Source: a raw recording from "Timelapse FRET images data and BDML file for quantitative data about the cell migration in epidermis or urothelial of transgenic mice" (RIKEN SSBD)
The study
The authors use intravital two-photon microscopy to compare cell movement in ear skin epidermis and bladder urothelium of anaesthetised adult mice expressing an ERK FRET sensor. Tissue is unwounded, needle-wounded (skin) or laser-ablated (bladder); some wounded mice receive the MEK inhibitor PD0325901 intravenously during imaging.

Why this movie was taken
It is one of several laser-wounded bladder recordings, with or without inhibitor. Cells express the cytoplasmic sensor EKAREV-NES, so nuclei are dark. Grey is the CFP channel alone, not a ratio, so brightness does not report ERK activity. A square about 100 µm a side was ablated between frames 14 and 17 (74-97 min, inferred from the images). PD0325901 (5 mg/kg) was injected at an unknown frame, perhaps about 3 h after wounding (unconfirmed). There are 56 frames, about 6 min apart, 0 to 335 min; frame 4 is black (missing). Scale 0.71 µm/pixel, field about 364 µm wide. Each frame is one optical plane; focus varies, so layer and brightness can change for optical reasons. Frames are not aligned, so whole-field jumps can be animal or stage motion.

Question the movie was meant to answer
How do urothelial cells around a laser wound move, if at all, before and after MEK inhibition?

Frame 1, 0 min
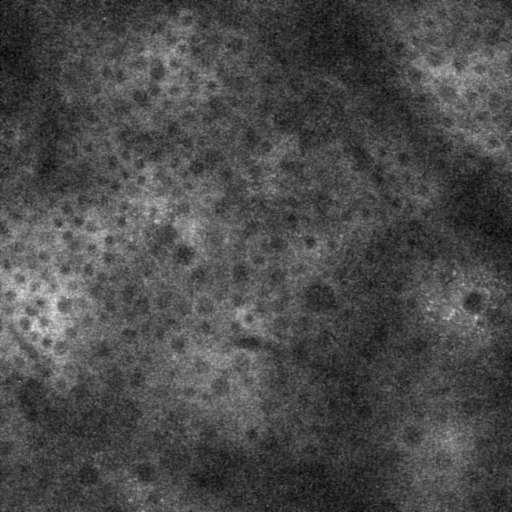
The bladder urothelium is a stratified barrier: small basal cells on a basement membrane, intermediate cells above them, and large, often binucleate umbrella cells sealing the surface against urine. In other work it turns over very slowly at rest, yet repairs injury quickly by cell migration and later proliferation. ERK, activated by MEK, often helps drive such movement; in other epithelia, ERK activity spreads from wound edges as cells move toward the damage. Laser ablation will test whether urothelial cells behave this way, and PD0325901 whether any movement needs MEK. Movement, not ERK activity, is what this single channel can report.

At this point the urothelium is unwounded and continuous, with no cleared area. EKAREV-NES fills the cytoplasm and leaves nuclei as dark discs. Closely packed nuclei about 6-8 µm across probably mark basal or intermediate cells, whereas a nucleus about twice as wide, surrounded by granular cytoplasm, may belong to an umbrella cell. Their presence in one optical plane suggests that the bladder wall undulates, so the plane cuts different layers in different places. Narrow dark gaps could be capillaries or folds. One frame cannot show whether cells are moving; the frames before ablation will provide that baseline.

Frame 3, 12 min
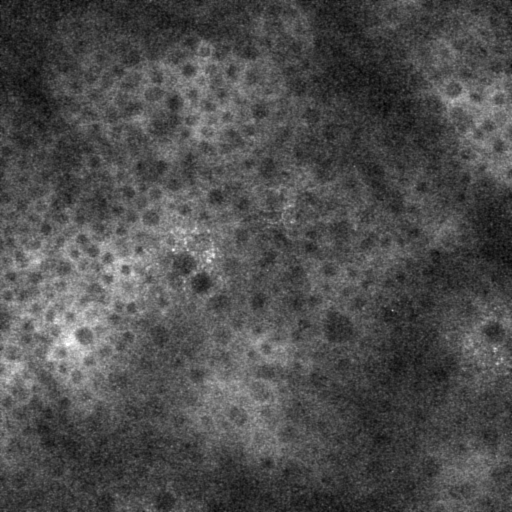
The unwounded urothelium is holding its arrangement, with no detectable cell migration over these 12 minutes. Widely separated nuclei are all displaced by about the same 24 µm in the same direction, and the close pair of large nuclei keeps its spacing of roughly 19-20 µm. Cells crawling on their own would change position relative to one another, so this shift is the bladder or stage moving as a whole.

That pair strengthens the umbrella-cell reading: two nuclei about 15 µm wide, near each other, lie within a single patch of punctate cytoplasm that spans about 60 µm at 6 min, the size expected of a binucleate umbrella cell. The small nuclei beside it probably belong to the underlying layers. The puncta may be endolysosomes or other autofluorescent vesicles, which are abundant in umbrella cells. Their brightening and partial loss by 12 min more likely reflect a changing focal depth than vesicle traffic, because other granular patches also come and go.

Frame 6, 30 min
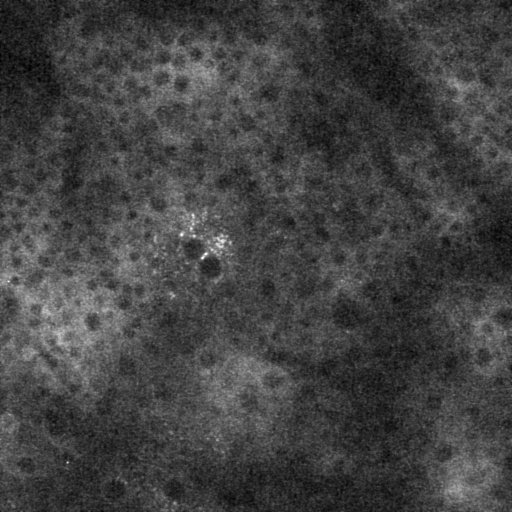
The unwounded urothelium still shows no detectable cell migration, extending the quiet baseline to 30 minutes. Nuclei far apart, including those in the small-cell patches and the large binucleate pair, shift together by about 8 µm up to 24 min. They then reverse sideways by about 16-18 µm in the next 6 min. Coordinated reversal on this scale fits movement of the bladder or stage, whereas crawling cells would trade neighbours. Shifts differ by only a few micrometres across the tissue, perhaps because the soft wall flexes slightly.

The probable umbrella cell keeps its two nuclei about 18 µm apart, with puncta clustered along the same side, so its internal layout is preserved. More puncta appear around and between these nuclei at 30 min, while those around a distant large nucleus disappear. The plane is therefore probably tilting or shifting through the curved wall, so these changes do not establish vesicle movement. Any sustained motion toward the later wound must stand out from this drift.

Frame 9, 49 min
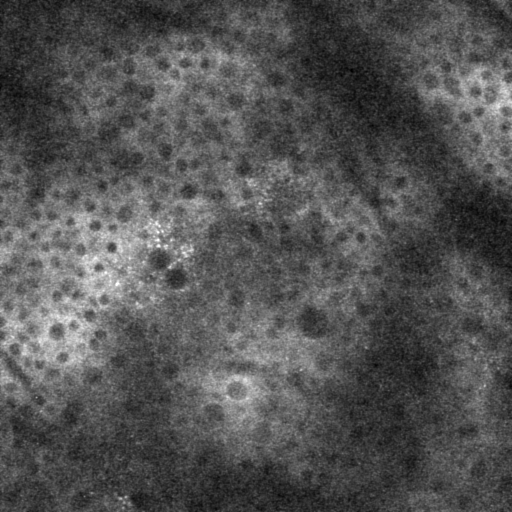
The unwounded urothelium keeps its cell arrangement, so the no-migration baseline now reaches 49 minutes. The whole sheet is carried about 25 µm net, back and forth rather than steadily: small-cell nuclei, the binucleate pair and a distant large nucleus all shift by nearly the same amount. The pair stays about 19 µm apart and small nuclei that can be followed keep their neighbours, as expected if the bladder or stage moved and the cells did not crawl.

At 37 and 43 min, puncta surround the probable umbrella cell's nuclei across roughly 60 µm, then fade on the far side by 49 min. The one-sided clustering I took for preserved internal layout was therefore probably only the part of the cell then in the optical plane. Another two large nuclei, about 22 µm apart, may mark a second binucleate umbrella cell; one gains a bright cytoplasmic rim at 49 min as packed small nuclei elsewhere sharpen, so a focus change is likelier than altered sensor expression.

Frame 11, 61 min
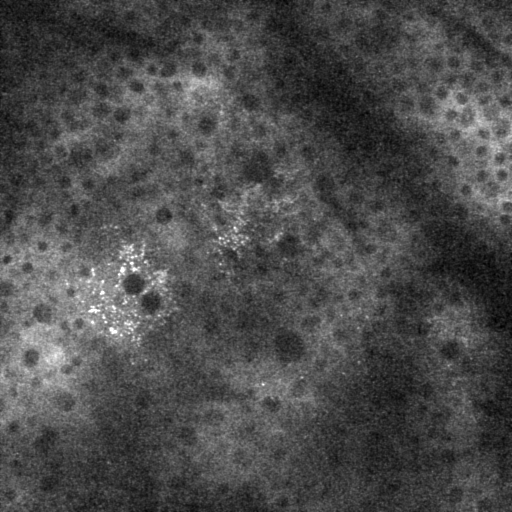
The unwounded urothelium still shows no detectable cell migration at 61 minutes, although the tissue is carried about 25 µm as a unit, roughly 10 µm by 55 min and 17 µm more by 61 min. The binucleate pair, the distant large nucleus and identifiable nuclei in the far small-cell patch share this net displacement, and the pair remains about 18 µm apart. Bladder or stage movement explains this better than crawling.

The optical plane has probably moved from the small-cell layers toward the umbrella layer: packed small nuclei beside the pair fade while the punctate patch around it fills out to about 75 µm. That extent supports one large umbrella cell. Its persistent clusters beside the nuclei suggest exposure of existing vesicles, not new ones. A neighbouring punctate territory also emerges, perhaps another umbrella cell. The second candidate pair disappears during the same focus change, so its identity and layer remain uncertain.

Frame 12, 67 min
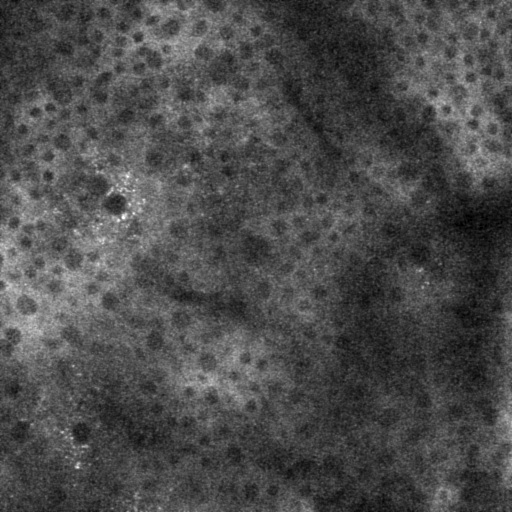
The unwounded urothelium is still not visibly migrating at 67 minutes, but the whole tissue has been carried about 75 µm in one step, the largest shift so far. The binucleate pair, the distant large nuclei and the far small-cell patch all move by nearly the same amount, and the pair stays about 19 µm apart. A sheet of cells could hardly crawl at about 12 µm/min in such unison, so the bladder moved or, possibly, the operator repositioned the field before ablation.

The optical plane has probably also dropped below much of the umbrella layer. The probable umbrella cell keeps one sharp nucleus with puncta mostly on one side, while small nuclei come into focus around and partly within its former punctate territory. This supports its lying over smaller cells, and the puncta need not have been lost. Newly imported tissue contains another large nucleus beside puncta, perhaps a further umbrella cell.

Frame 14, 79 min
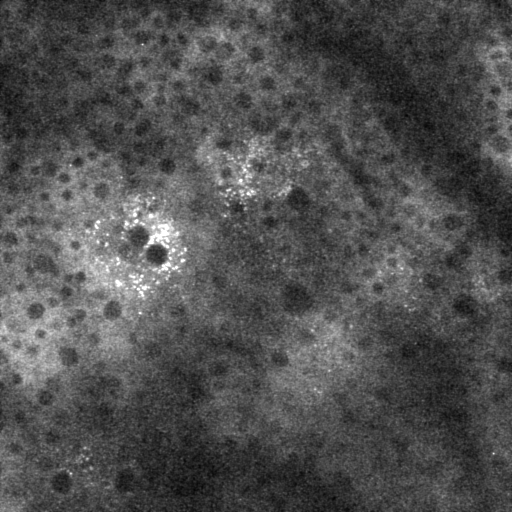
The urothelium remains intact at 79 min, with no cleared square and no detectable cell migration. The binucleate pair, the distant large nuclei and traceable nuclei nearby are all carried about 45-50 µm in roughly the same direction: about 20 µm by 73 min and 27 µm more by 79 min. The pair stays about 19 µm apart, so the bladder or stage moved again and no cells can be seen closing ranks.

The optical plane has probably returned to the umbrella layer. Puncta again surround both nuclei across about 70 µm, within 12 minutes of being largely out of view, supporting the earlier reading that vesicles were not lost. A second territory of similar width emerges next to a large nucleus, with fainter ones farther off, as expected if several umbrella cells tile the surface. Small nuclei within these territories probably belong to cells below. The simultaneous fading of packed small nuclei favours refocusing over a vesicle response, though brightness alone cannot exclude one.

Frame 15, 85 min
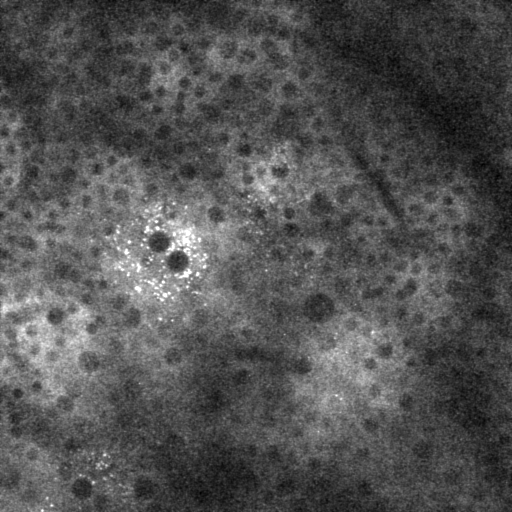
The urothelium remains unwounded at 85 min, with no cleared square and no detectable cell migration. The binucleate pair, the distant large nuclei and the lone nuclei near them are all carried about 15-16 µm in nearly the same direction, while the pair stays about 19 µm apart. This is again the bladder or stage moving. Beneath that drift the sheet is slowly stretching: since 49 min, nuclei across the field have spread apart by about 2-4% in both directions without changing neighbours. Slow filling of the bladder, relaxation of its wall or flattening of a curved surface could do this; crawling would not spread cells so evenly. Stretch may matter physiologically, because in other work distending the mouse bladder activates urothelial ERK (PMC5112504), though nothing here reports ERK.

In the probable umbrella cell, the dense vesicle cluster beside the nuclei and the arc on the opposite side keep their places relative to the nuclei. With the plane matching well here, this is better evidence than before that the vesicle layout is stable, at least over 6 minutes.

The second punctate territory largely vanishes as small nuclei sharpen around it and farther out, so the plane probably cuts a more basal layer there through the undulating wall. A slit about 60 µm long and 6 µm wide also becomes clearer; it could be a capillary or a fold, but its shape does not fit the expected wound.

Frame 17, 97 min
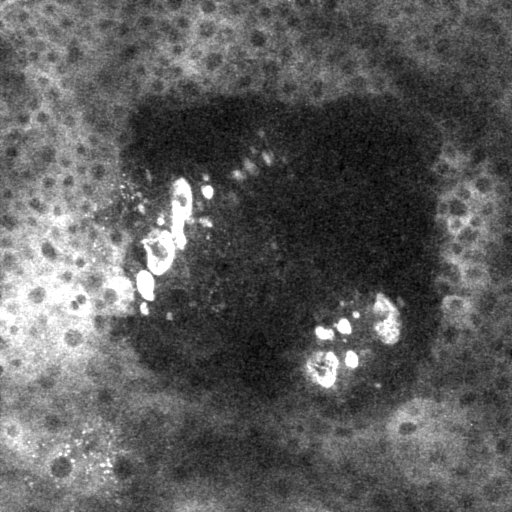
The urothelium has now been wounded: between 91 and 97 min the laser removed or bleached sensor-bearing cytoplasm across an area roughly 220 by 210 µm. That is about twice the stated side length. Recoil is unlikely to explain the difference, because two surviving large nuclei about 44 µm apart beyond one corner keep their spacing and shift only some 6 µm. The nearly straight margins and a right-angled step instead point to the scanned laser pattern.

The binucleate pair, the distant large nucleus and the second punctate territory are no longer recognisable. The pair lay just inside the margin, where a few remaining puncta may be remnants of that umbrella cell. The intensely bright bodies, some hollow and up to about 20-30 µm long, are probably heat-coagulated, autofluorescent debris, although gas bubbles could contribute to their shape.

Cells along the margins still exclude the sensor from their nuclei, so many probably survive. None has visibly entered the wound, making this the starting edge for judging migration, though loss of signal alone cannot distinguish cell death from bleaching.

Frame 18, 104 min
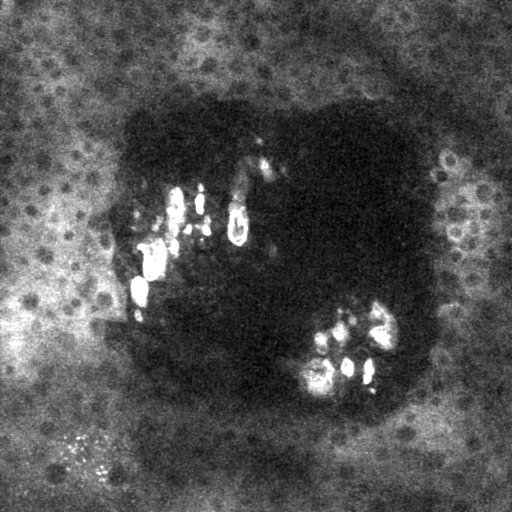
The wounded urothelium has not begun to close: in the first minutes after ablation, no cells have visibly entered the cleared area. The two large nuclei beyond one corner remain about 44 µm apart and shift about 6 µm together with the debris and the stepped margin, so most of this displacement is the bladder or stage moving. Nuclei beyond the opposite margin are displaced about 3 µm less toward the stepped side. That could be slight stretching or recoil, but it is within the earlier flexing of the wall.

Several cells on that opposite margin now appear as discrete, bright-rimmed rings about 10-13 µm across. They may be rounding up after injury or loosening from neighbours, although refocusing could sharpen them too. The possible umbrella-cell puncta at the stepped margin have largely faded, while a hollow body about 30 µm long appears inside the wound. Loose debris or a gas bubble could have drifted there, or the plane may have reached it; it is unlikely to be a migrating cell.

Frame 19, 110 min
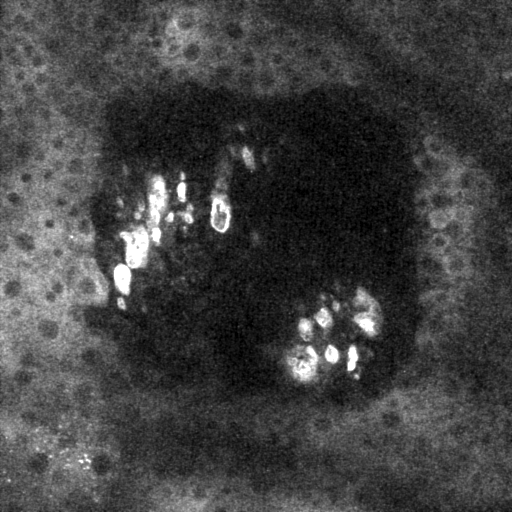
The wounded urothelium is still not visibly closing, roughly 13-19 minutes after ablation. Nuclei on several sides of the wound, the stepped margin and the debris are all carried about 14-15 µm in nearly the same direction, so the bladder or stage moved. The two large nuclei stay about 43-44 µm apart, and the cleared area keeps its width to within a few micrometres, with no cell front advancing past the debris. This could be a delay while surviving cells loosen their attachments and become motile, but the cause cannot be seen here.

On the margin opposite the step, the bright-rimmed rings blur and several lose their sharp outlines, which weakens my suggestion that those cells were rounding up; changing focus explains it better. The hollow body keeps its position relative to other debris, so it is probably coagulated material held in the wound bed that came into focus at 104 min, and not a freely drifting fragment or bubble.

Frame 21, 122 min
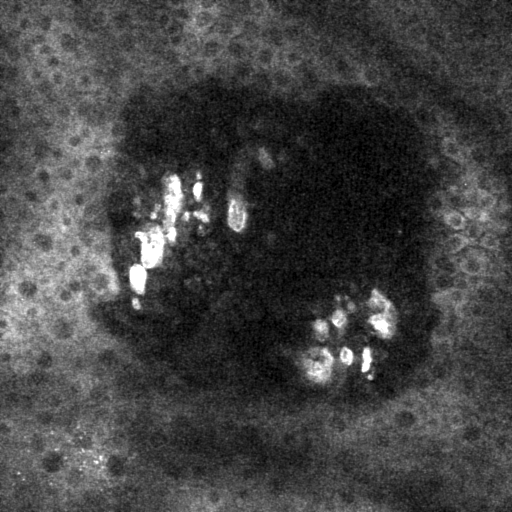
The wounded urothelium is still in a lag, with no detectable closure about 25-31 minutes after ablation. Nuclei on opposite sides of the wound and the coagulated debris are carried about 10-11 µm in the same direction, roughly half in each 6-min step, so the bladder or stage is drifting. The two large nuclei stay about 45 µm apart, and the margins keep their distance from the debris to within a few micrometres. Nuclei beyond one straight margin shift 2-3 µm more, mostly sideways rather than into the wound, which fits wall flexing.

Opposite the step, bright outlines sharpen again and now form an angular, closely packed mesh a few cells deep. Intact small cells touching their neighbours fit this better than rounding or loosening, though injury could have altered their shape. Very faint rounded outlines on the wound floor could be bleached survivors or remnants; their faintness and lack of connection to the margin give no evidence of invading cells.

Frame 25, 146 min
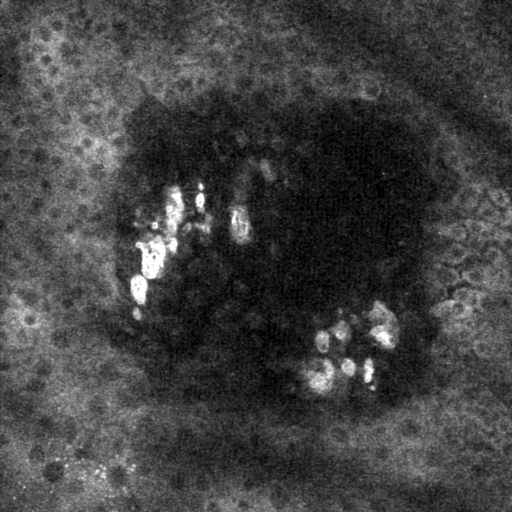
The wounded urothelium still shows no convincing closure 49-55 minutes after ablation, but the cells along the margin opposite the step may be loosening from one another. Narrow dark clefts separate several of them by 140 min and persist at 146 min, where a tight mesh stood before. Swelling of the spaces between cells, cell retraction or weakened junctions could open such gaps, perhaps ahead of migration; a shift to another layer could also expose them. If real, they limit my earlier inference that these cells remained in close contact.

The debris and the two large nuclei beyond one corner are carried together about 7 µm, mostly by 128 min with a brief partial reversal, and the nuclei stay about 45 µm apart, so the bladder or stage moved. The notch of the step becomes greyer and less distinct. Surviving cells may be extending a few micrometres into it, but nuclei there also blur, and no cell can be followed past the old margin.

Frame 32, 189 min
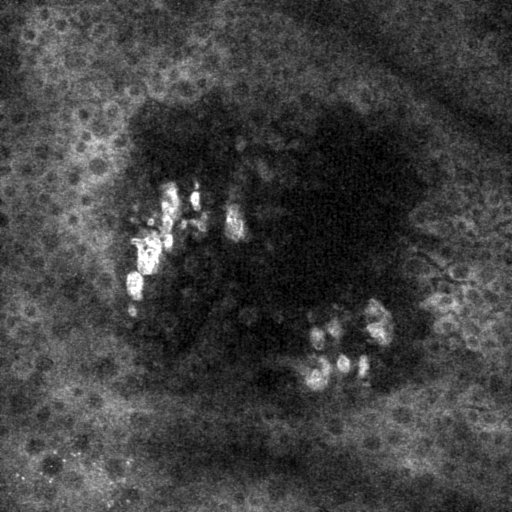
The wounded urothelium has begun to close, 92-98 minutes after ablation. Since 146 min, cells on every side of the wound have moved about 2-8 µm woundward relative to the coagulated debris, with those behind the stepped margin gaining about 5 µm and those opposite it 6-8 µm. The two debris clusters keep their spacing to within about 1 µm, so shrinkage of the wound bed does not explain this. Groups of nuclei keep their arrangement as they move, and cells tens of micrometres behind the edge move too. At roughly 0.1-0.15 µm/min this fits slow collective crawling. Refocusing through a sloping margin could shift the visible edge, but would hardly carry nuclei inward from all sides at once.

On the margin opposite the step the clefts persist and lengthen, one reaching about 45 µm from the wound edge. Cells may be pulling apart as the front moves, though a tissue fold or a vessel in the underlying wall could look the same.

Faint rounded outlines on the wound floor show slightly better and have kept their places relative to the debris since 146 min. They are therefore probably dead or bleached cells left in position and not invaders.

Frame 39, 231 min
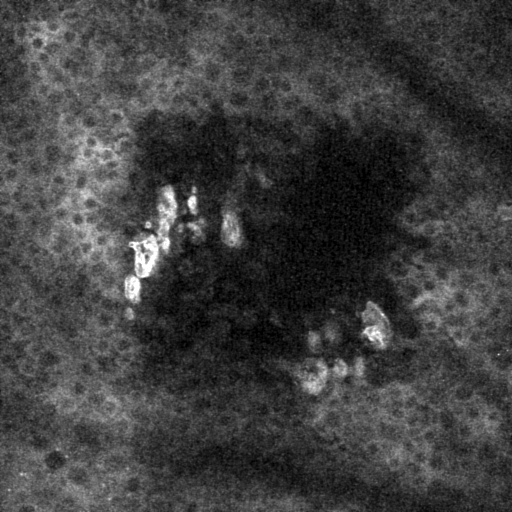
The wounded urothelium is now closing from all sides, 134-140 minutes after ablation. Since 189 min, cells around the whole wound have moved about 4-9 µm woundward relative to the coagulated debris. Beyond one corner, the better-defined of the two tracked large nuclei has moved about 6-7 µm woundward, opposite in direction to the debris' own roughly 3 µm drift. Cells behind the stepped margin advance about 6-7 µm and those opposite it about 8-9 µm. The debris clusters approach each other by less than 1 µm, so contraction of the wound bed contributes little. At about 0.15 µm/min, slightly faster than before, this fits slow collective crawling in which cells behind the edge move with it, although pull from the surrounding wall is not excluded.

The long cleft becomes less distinct, perhaps closing or leaving focus, as does the second large nucleus. With injection time unknown, this movement cannot yet be assigned to before or after MEK inhibition.

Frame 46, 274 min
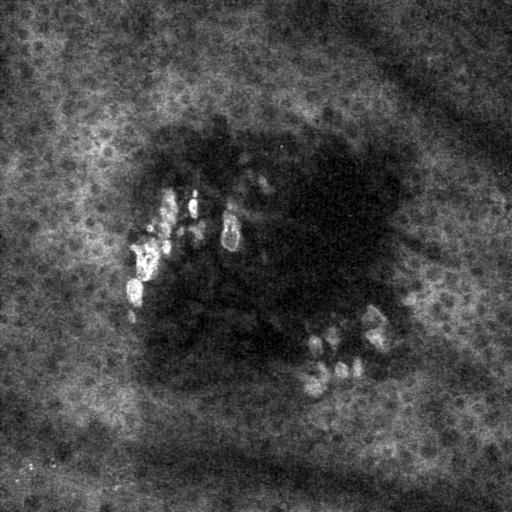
The surviving urothelium is closing the wound from every side, at the fastest pace so far, about 177-183 minutes after ablation. The debris shifts only about 2-3 µm and its two clusters approach by only about 1 µm, while cells all round the wound move about 7-10 µm woundward since 231 min. The trackable large nucleus, some 70 µm behind the nearest margin, moves roughly 8-9 µm, and cells behind the stepped margin move about 7 µm.

At about 0.2 µm/min, with cells far behind the edge moving as much as those beside it, this fits a sheet advancing collectively. Tension in a contracting wall is a weaker explanation: a broad dark band beyond one corner, probably a vessel or fold of the underlying wall, holds its place relative to the debris to within about 2 µm while nearby cells move 7 µm woundward. The epithelium therefore seems to slide over the wall.

A dark cleft beside the margin opposite the step is distinct again close to its earlier place, so its fading was probably a focus change and not closure. There is no slowing yet; if injection was near 3 h, this is mostly movement before MEK inhibition, but that timing is unconfirmed.

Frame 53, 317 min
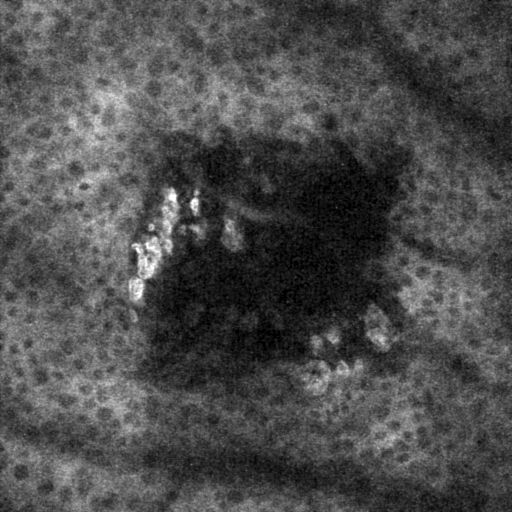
The surviving urothelium is still edging into the wound 220-226 minutes after ablation, but more slowly. The debris shifts only about 2 µm. Relative to it, cells around the whole wound advance about 4-8 µm since 274 min: about 5 µm behind the stepped margin, 6 µm opposite it. The cleared area, originally about 220 by 210 µm, is now roughly 175 µm across. The pace falls from about 0.2 µm/min before 280 min to 0.17 and then nearer 0.12 µm/min by the end. That drop exceeds the measurement error. If PD0325901 went in near 3 h, MEK inhibition is a candidate cause, but natural slowing, or a view shifting to a slower cell layer, could produce it too.

The optical plane has probably moved toward the basal layers and stroma: nuclei sharpen around the wound, the hollow debris dims, and a curved strand some 80 µm long is clearest at 305-311 min, then partly fades. The dark cleft at the margin lies in line with this strand and has stayed within about 2 µm of its place across its width since 189 min, while the cells beside it moved about 20 µm woundward, some 7 µm of that across the cleft. Strand and cleft are therefore probably one vessel or fold in the underlying wall, exposed in the wound and dark under labelled cells, and not cells pulling apart.

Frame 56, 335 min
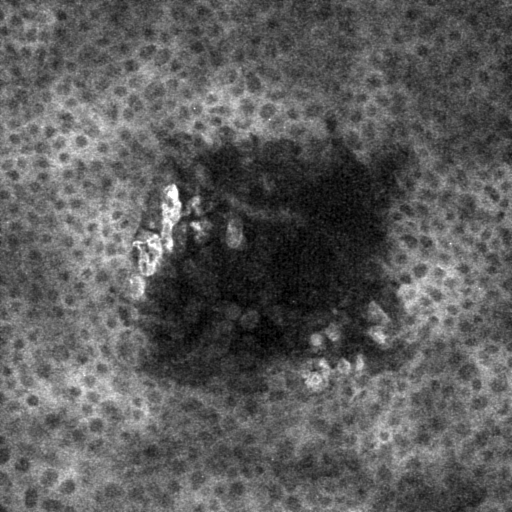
The surviving urothelium is still creeping inward in these last 18 minutes, but slowly. Cells on every side gain about 1-3 µm on the debris, roughly 0.1 µm/min, about half the pace seen around 250-280 min. Movement has therefore slowed without stopping. MEK inhibition could cause this, but so could natural slowing or a plane that now samples a different layer.

Small nuclei sharpen into a nearly continuous mosaic around the wound, probably because the plane now cuts the basal or intermediate layers. The cleft beside the margin and the broad dark bands farther out largely give way to these cells, as expected if those dark features belong to vessels or folds of the underlying wall and fade with the focus change.

Faint rounded bodies about 12-14 µm across on the wound floor are clearer, and several have kept their places relative to the debris to within a few micrometres since about 146 min. Such fixed positions suit remnants or bleached cells of the ablated sheet much better than crawling immune cells.

The movie ends with the wound open, about 175 by 160 µm. It supports inward movement from all sides after a lag, then a slowdown, but without a known injection time it cannot show whether that movement needs MEK.

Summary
The urothelium is a layered urine barrier: small cells beneath large umbrella cells. Before wounding (0-91 min), its cells kept their neighbours while the whole tissue was displaced repeatedly and slowly stretched by about 4-5%, perhaps as the bladder filled or its wall relaxed. A binucleate cell with a punctate territory about 75 µm wide at 61 min is probably an umbrella cell.

Ablation between 91 and 97 min left a cleared area of about 220 by 210 µm, larger than the stated square, with bright debris that is probably coagulated. Cells around it still excluded the sensor from their nuclei, so many probably survived. No convincing closure followed for roughly 50 minutes. By 189 min cells on every side had moved woundward relative to the debris. Their pace rose to about 0.2 µm/min by 250-280 min, then fell to roughly 0.1 µm/min by 317-335 min, without stopping. Cells far behind the edge moved at least as much as those near it, while dark bands of the underlying wall stayed nearly still, so the epithelium seems to slide over the wall as a sheet. The wound stayed open at about 175 by 160 µm.

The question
The movie answers this partly. Before wounding, cells show no detectable migration (0-91 min). Afterwards they lag for about 50 minutes, then move collectively toward the wound from all sides (146-335 min), gaining about 19-33 µm on the debris. The effect of MEK inhibition remains open, but there is a hint. The slowdown begins about 3 h after wounding, near the expected injection. In an undrugged bladder wound from the same dataset, cells moved at about 0.28 µm/min 2.5-4 h after wounding and still about 0.24 at 4.5-5 h. In the two other inhibitor recordings they slowed earlier and further, one to 0.04 µm/min by 5 h, the other to 0.03 by 2-3 h. This fits slowing by the inhibitor, but injection times are unknown, there is one undrugged wound, wounds differ in size, and in this movie the plane shifts toward the basal layers during the slowdown.

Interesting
1. Between 146 and 317 min, cells 150-200 µm from the wound centre moved about 26 µm woundward, against about 18-22 µm nearer the edge, while a cleft and a dark band in the underlying wall hardly moved. The sheet may crawl over its substrate and crowd toward the wound. I am fairly sure of the movement and moderately sure of the sliding; the smaller near-edge value could be biased by the static wound. Three-dimensional imaging with a stromal marker, plus myosin or Rac inhibition, could test it.

2. Tissue reaches and surrounds much of the lower debris cluster by 335 min, whereas at 104 min the cluster lay inside the cleared area. Cells may pass under or around coagulated material without first removing it. Confidence is low to moderate, because the plane changed. Membrane-labelled cells in z-stacks would test it.

3. Faint rounded bodies, 12-14 µm across, are just visible on the wound floor at 122 min and clearer later. Several keep their places relative to the debris from about 146 to 335 min, so they are probably dead or bleached cells of the ablated sheet, not invaders. Their fixed position is fairly sure, their identity is not. A death dye, a leukocyte reporter and photoconverted epithelium would distinguish them.

